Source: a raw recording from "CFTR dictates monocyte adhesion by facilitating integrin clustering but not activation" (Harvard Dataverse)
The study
The authors examine how CFTR, the chloride channel mutated in cystic fibrosis, affects monocyte adhesion through integrins. In this assay, monocytes are perfused through a chamber that the paper describes as coated with P-selectin and ICAM-1. The cells' source is not recorded here; other folders use human blood monocytes.

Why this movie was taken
It is one of many fields recorded on three days, with or without the chemokine CCL2 and with 0, 10 or 50 µM CFTR inhibitor, to compare cell behaviour under flow. This field: 50 µM inhibitor (compound and timing not recorded), no CCL2 (inferred from the folder label). 'Adherence' names the assay, not what each cell does. Transmitted light with DIC-like relief; nothing is fluorescent, so integrins cannot be seen. Dark bands at top and bottom appear to be channel walls. Flow runs right to left (inferred). Single panel, all 30 raw frames, 0.1 s apart (inferred), 0 to 2.9 s; about 0.97 µm per pixel (inferred), so about 500 µm across. No registration or shading correction. Shear stress and time since flow began are unknown; cell density varies between fields. No addition during the movie is recorded.

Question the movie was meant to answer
How do monocytes given CFTR inhibitor without CCL2 behave on the coated surface under flow, over about 3 s?

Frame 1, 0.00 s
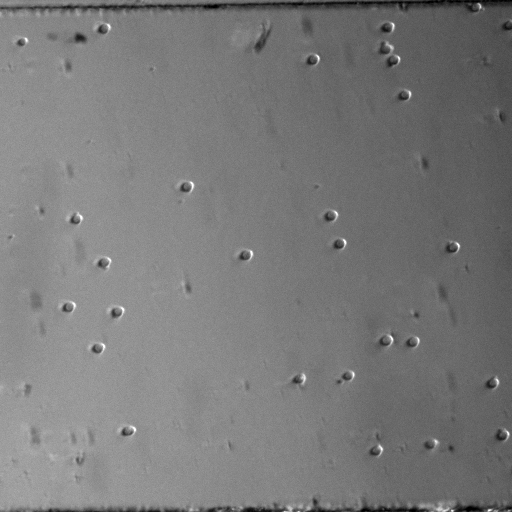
Monocytes leave the bloodstream in steps, and this chamber rebuilds the first ones. In other work, P-selectin catches PSGL-1 on the cell's microvilli with bonds that form and break quickly, so shear pushes the cell along in a slow roll. Integrins such as LFA-1 and Mac-1 can then bind ICAM-1. They hold the cell firmly once signals, typically from a chemokine such as CCL2, have shifted them to extended, high-affinity forms. Here no CCL2 is given, so strong integrin activation is not expected by default. The test is whether 50 µM CFTR inhibitor changes the balance between rolling, arrest and release, perhaps through altered chloride handling, though how that would reach integrins cannot be seen here.

Just under thirty monocytes lie scattered between the channel walls, mostly singly, with a few close neighbours that may be chance or secondary capture. They are compact and round to slightly oval, roughly 12 µm across, with no flattened skirt or leading edge, so none has visibly spread or polarised. Their crisp outlines in one focal plane place them at or near the coated surface. One frame cannot separate rolling from arrest, since both can leave a cell round; displacement over the next frames will.

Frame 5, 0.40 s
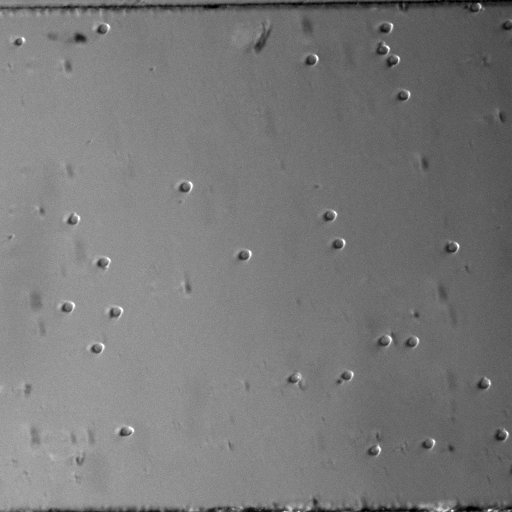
The monocytes are mostly still being pushed along the surface, so the frames favour slow rolling over uniform firm arrest. Against stationary surface marks, which hold to within about 0.1-0.2 µm, most cells creep downstream by roughly 0.5-2.5 µm in 0.4 s, with a median near 1 µm (about 2.5 µm/s). A few cells go faster, and one close to its neighbours near the upper wall barely moves (about 0.1 µm), so arrest of individual cells remains possible.

The motion is uneven. The fastest cell, near the upstream edge, advances only about 1 µm in 0.2 s, then slips about 7 µm in the next 0.2 s and blurs as it moves. Another fast cell changes its surface relief while advancing about 5 µm, consistent with turning over. Such hold-and-slip fits a handful of bonds, probably P-selectin-PSGL-1, carrying the load until the rear ones break. Tracked cells stay round and attached, with no visible spreading. Without the untreated fields, none of this can be credited to the inhibitor.

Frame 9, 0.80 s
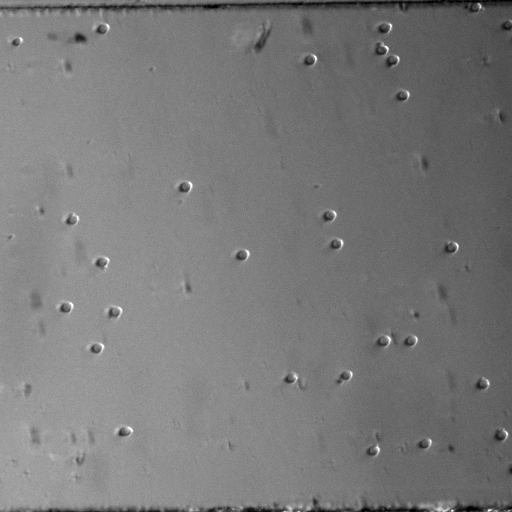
The monocytes continue to roll slowly, and the spread in their speeds points to bonds on individual cells rather than to the flow alone. Most advance about 0.5-2 µm downstream over 0.4 s. The slowest cell by the upper wall moves no more than about 0.4 µm, while its closest neighbour creeps about 1.2 µm. The two meet similar flow, so they probably differ in bond number or strength; a longer hold is needed to call this arrest.

Fast steps pass from cell to cell. Near the lower wall, one monocyte creeps for about 0.2 s, then slips roughly 3 µm in the next 0.2 s; another travels a similar distance mostly early, changes its relief as if turning, and slows. The upstream-edge cell that slipped before now moves about 1.4 µm, half of it in the first 0.1 s, and its neighbours about 0.4 µm, so the earlier slip was followed by recapture, probably as new P-selectin-PSGL-1 bonds formed at the front. No tracked cell detaches, spreads or polarises. Weak or brief ICAM-1 binding could also slow them, and these frames cannot separate the two.

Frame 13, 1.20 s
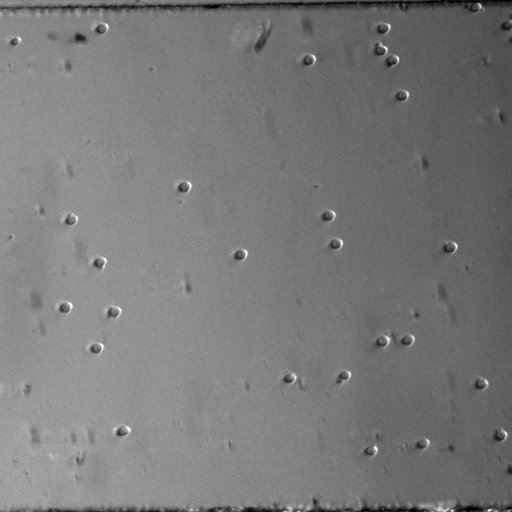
Rolling remains the dominant behaviour, with no shift toward arrest or release. Most monocytes advance about 1-2 µm downstream in 0.4 s (roughly 2-5 µm/s), as expected if bonds at the rear break and are replaced. The slowest cell by the upper wall moves about 0.5 µm, which is small but more than the fixed surface marks do. A few others scattered elsewhere are just as slow, so it may be the slow end of a rolling range rather than a separate, arrested state. Near the upper wall, two more monocytes begin to roll in over the upstream edge.

The clearest slip is in the upstream cell of the mid-channel pair nearer the lower wall. It creeps for about 0.2 s, then speeds up, covering about 3 µm in all, more than half of it in the last 0.1 s. Its surface relief shifts, suggesting that it turned as load-bearing bonds failed. It closes on its slower neighbour without touching it, so cell-cell contact does not explain the step. No tracked cell spreads or detaches.

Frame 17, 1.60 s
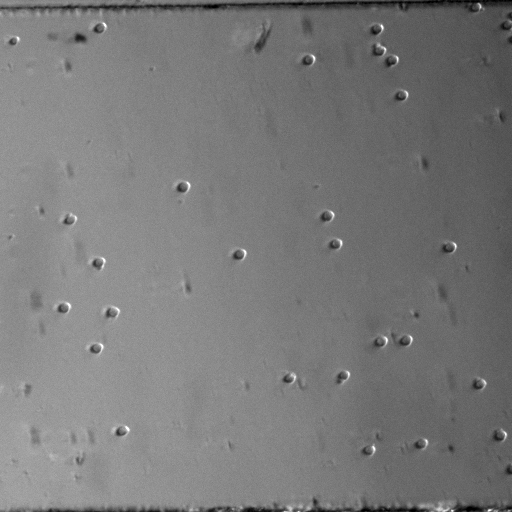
Slow rolling continues, and the clearest slip now belongs to the cell nearest the wall in the upper-wall group. It holds for about 0.1 s, travels roughly 5-6 µm over the next 0.2 s and then slows, nearly 7 µm in all. Its altered surface relief suggests turning: if it rolls without sliding, that distance would rotate a 12 µm cell by about 60°. Probably a few load-bearing P-selectin-PSGL-1 bonds broke and new ones then caught it. Two cells two or three body lengths away move only about 2 µm and 0.4 µm, without a jump, so a surge in flow is an unlikely cause.

Most other monocytes advance about 0.5-2 µm, including the cell that slipped in the previous interval, again consistent with recapture. The slowest move about 0.4 µm. The slow cell of the upper-wall group lies farther from that wall than the one that slipped, so weaker flow beside the wall does not explain its stillness; more or longer-lived bonds are likelier. No tracked cell visibly detaches or spreads.

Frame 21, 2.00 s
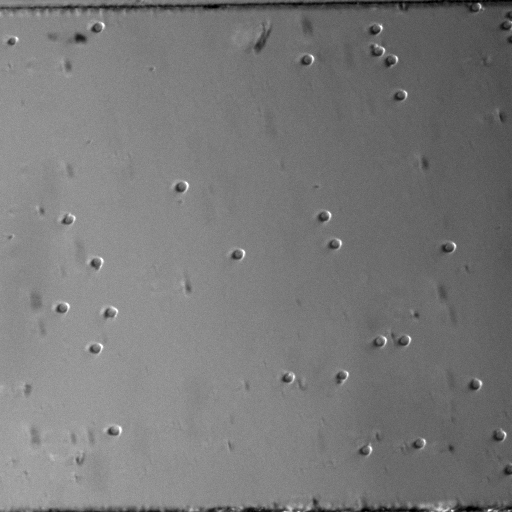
The monocytes keep rolling, and the stepwise release and recapture now shows most clearly in the downstream cell nearest the lower wall. It moves about 7 µm in all, roughly 2.5 µm of it in the first 0.1 s and 2 µm in the next, then slows to about 1-1.5 µm per 0.1 s. Its relief changes with the jump, as if it turned, and it stays in focus, so it was probably caught again by new P-selectin-PSGL-1 bonds rather than lost to the flow. Its continuing creep argues against firm arrest.

Near the upstream edge, another cell does the reverse, holding for about 0.1 s and then moving roughly 3.7 µm at a nearly even pace. This different timing again favours bond failure on individual cells over a surge in flow. The last cell to slip near the upper wall has slowed to about 1 µm.

One mid-channel monocyte moves only about 0.5 µm, so weak flow beside a wall cannot explain all the slow cells. More or longer-lived bonds are likely, though weak integrin binding remains possible. I see no spreading or detachment.

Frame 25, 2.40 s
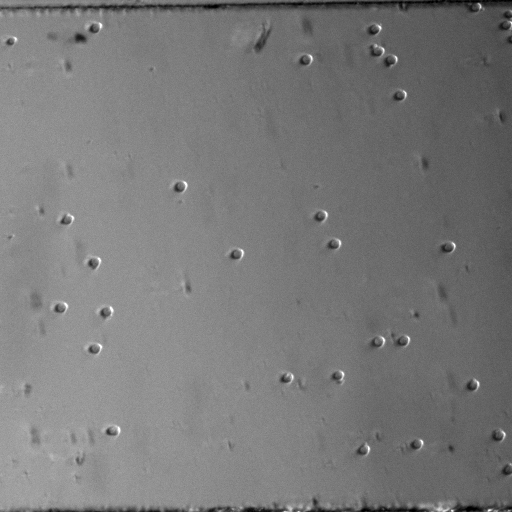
The monocytes remain in slow, bond-limited rolling, with this interval's faster movement looking more like sustained creep than abrupt slips. Most advance about 0.5-2 µm, but three well-separated cells (two mid-channel, one downstream) cover roughly 3-4 µm each. The upper of the mid-channel pair moves fairly evenly, near 0.8-1 µm per 0.1 s, as expected if rear bonds break and are replaced without a long hold.

The lower mid-channel cell creeps for about 0.1 s, then covers about 2.5 µm in 0.2 s as it passes a small knob at its flank. The knob stays fixed on the surface and lay clear ahead of the cell at the start, so it is a surface body the monocyte is rolling past, not a membrane projection, and it says nothing about slipping.

The downstream cell nearest the lower wall, which jumped about 7 µm last time, now moves only about 1.5 µm and slows through the interval, supporting recapture. The recently slipped upstream cell also slows after an early step. I see no detachment or spreading, and no brief hold long enough to establish integrin-mediated arrest.

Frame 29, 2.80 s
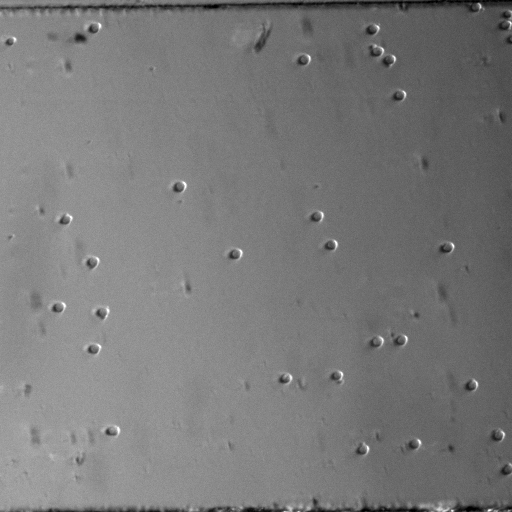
The monocytes still roll at their own pace. Two neighbours about 30 µm apart in mid-channel show this best: the upper one slips about 2 µm in the first 0.1 s, then slows to a creep, while the lower holds for about 0.2 s before advancing roughly 2.5 µm. Opposite timing at such close range is hard to explain by a flow surge and points to each cell's own load-bearing bonds. A downstream cell also covers about 4 µm fairly evenly and becomes more angular, which could be turning or slight deformation under load.

Two cells change places in the speed range. The slowest cell of the upper-wall group, which had barely crept, now moves about 1.6 µm, so its long hold was not firm arrest. The downstream cell nearest the lower wall, which slipped about 7 µm earlier, now hardly moves (about 0.1-0.5 µm). A recaptured cell can thus stop almost completely for 0.4 s, through several selectin bonds or brief ICAM-1 engagement. Most others advance about 0.5-2 µm.

After 2.8 s without visible detachment or spreading, slow rolling dominates. Without untreated fields, the inhibitor's contribution remains unknown.

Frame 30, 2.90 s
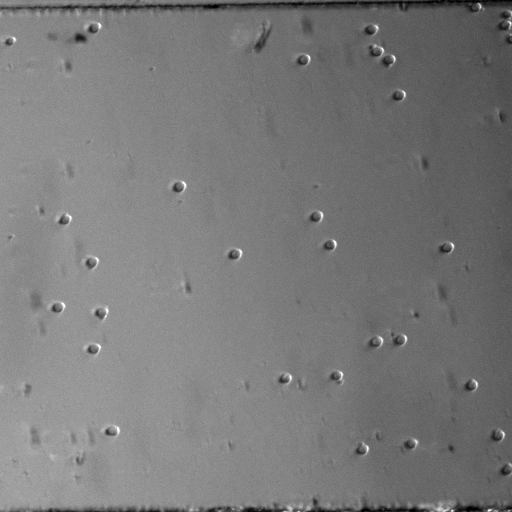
The monocytes end the movie still rolling, with one last abrupt slip. The upstream cell of the pair nearest the lower wall jumps about 3.5-4 µm in 0.1 s, closing the gap to a fixed surface mark just ahead. Its downstream partner advances 1 µm or less and the cell behind it does not measurably move, so the flow probably did not surge. More likely its few load-bearing P-selectin-PSGL-1 bonds failed together. It stays in focus near the surface, but the movie ends before showing whether it is recaptured or released.

Elsewhere, monocytes move between nothing measurable and about 1.3 µm; a single 0.1 s step is too short to call the still ones arrested. Over 2.9 s, most cells roll slowly with individual holds and slips, without visible spreading, which fits transient selectin bonds with little sign of widespread integrin arrest. Weak ICAM-1 binding in the slowest cells remains possible. Whether the inhibitor shaped this needs the untreated and CCL2 fields.

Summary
Monocytes in this chamber probably roll on P-selectin bonds that form ahead of each cell and break behind it under shear. Firm arrest would need activated integrins to hold ICAM-1. From 0.00 to 2.90 s, round monocytes crept downstream by about 4-20 µm (median near 11 µm), averaging just under 4 µm/s. They moved by holds and slips: an upstream cell slipped about 7 µm by 0.40 s, an upper-wall cell nearly 7 µm by 1.60 s and a lower downstream cell about 7 µm by 2.00 s. Those cells then slowed, consistent with recapture; the last one almost stopped from 2.40 to 2.80 s. The last slip, about 3.5-4 µm at 2.80-2.90 s, has no visible outcome. Steps in different cells were uncorrelated, as expected if each cell's own bonds, not the flow, set its timing.

The slowest cell in the upper-wall group moved about 4 µm, much of it after 2.40 s, so it was rolling slowly. Only a cell-like body against the upper wall stayed fixed, and it may be trapped there. Three monocytes rolled in at the upstream edge. I saw no spreading or detachment.

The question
Without CCL2 and with 50 µM inhibitor, nearly all monocytes roll slowly and unevenly rather than arresting or releasing. The movie answers the descriptive question clearly for these 3 s: comparing 0.00 with 2.90 s shows net movement in every measured cell away from the wall, and 0.80, 1.60 and 2.40 s show it continuing.

It answers the wider question only partly. Two untreated fields without CCL2 from the same day roll at overlapping speeds (moving cells cover a median of about 8-10 µm in 2.9 s, against 8-10 µm in this field and a second inhibitor field), so there is no sign here that the inhibitor alone changes rolling. A few round bodies stay fixed in the untreated fields, but densities differ and time under flow and shear are unknown, so this is not a test of arrest. In other work from monocytes lacking CFTR, the reported adhesion defect was in integrin clustering rather than integrin activation, in chemokine-induced adhesion (PMC13685610); without CCL2, this field may not call on that step. Selectin-dominated rolling is an inference, since neither receptor is visible. In neutrophils, P-selectin engagement alone can extend β2 integrins near the bond in under a second (PMC9692129), so some ICAM-1 braking could be present. Three seconds also cannot exclude slower arrest, spreading or detachment.

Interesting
1. Speed differs between neighbours, but it is not simply a fixed trait. One mid-channel cell moved about 4 µm in 2.9 s while a neighbour some 40 µm away moved about 15 µm, yet that neighbour covered less than 3 µm in its first 1.2 s and then sped up. Only three cells stayed at about 1 µm or less in every 0.4 s interval to 2.8 s. Cells may differ in PSGL-1, microvilli or weak integrin binding, or may just be passing through a long hold. Track longer, stain PSGL-1 and block LFA-1 and Mac-1.

2. One cell in the upper-wall group carries a small body, about 3 µm, on its flank from 0.00 to 2.90 s. It shifts a few micrometres toward the cell's leading side, as a marker on a turning cell would. It could be a bleb or a bound platelet. Staying near the rolling axis would let it persist without passing underneath. I am fairly sure it travels with the cell, and unsure what it is. CD41 and membrane labels would tell.

3. Roughly 28 monocytes rolled without a visible loss, and I saw no capture from free flow. Rolling may be stable here, or perfusion may already be in a cell-free phase. Moderate confidence, given the short record. Longer movies with stepped shear and P-selectin blockade would measure release.

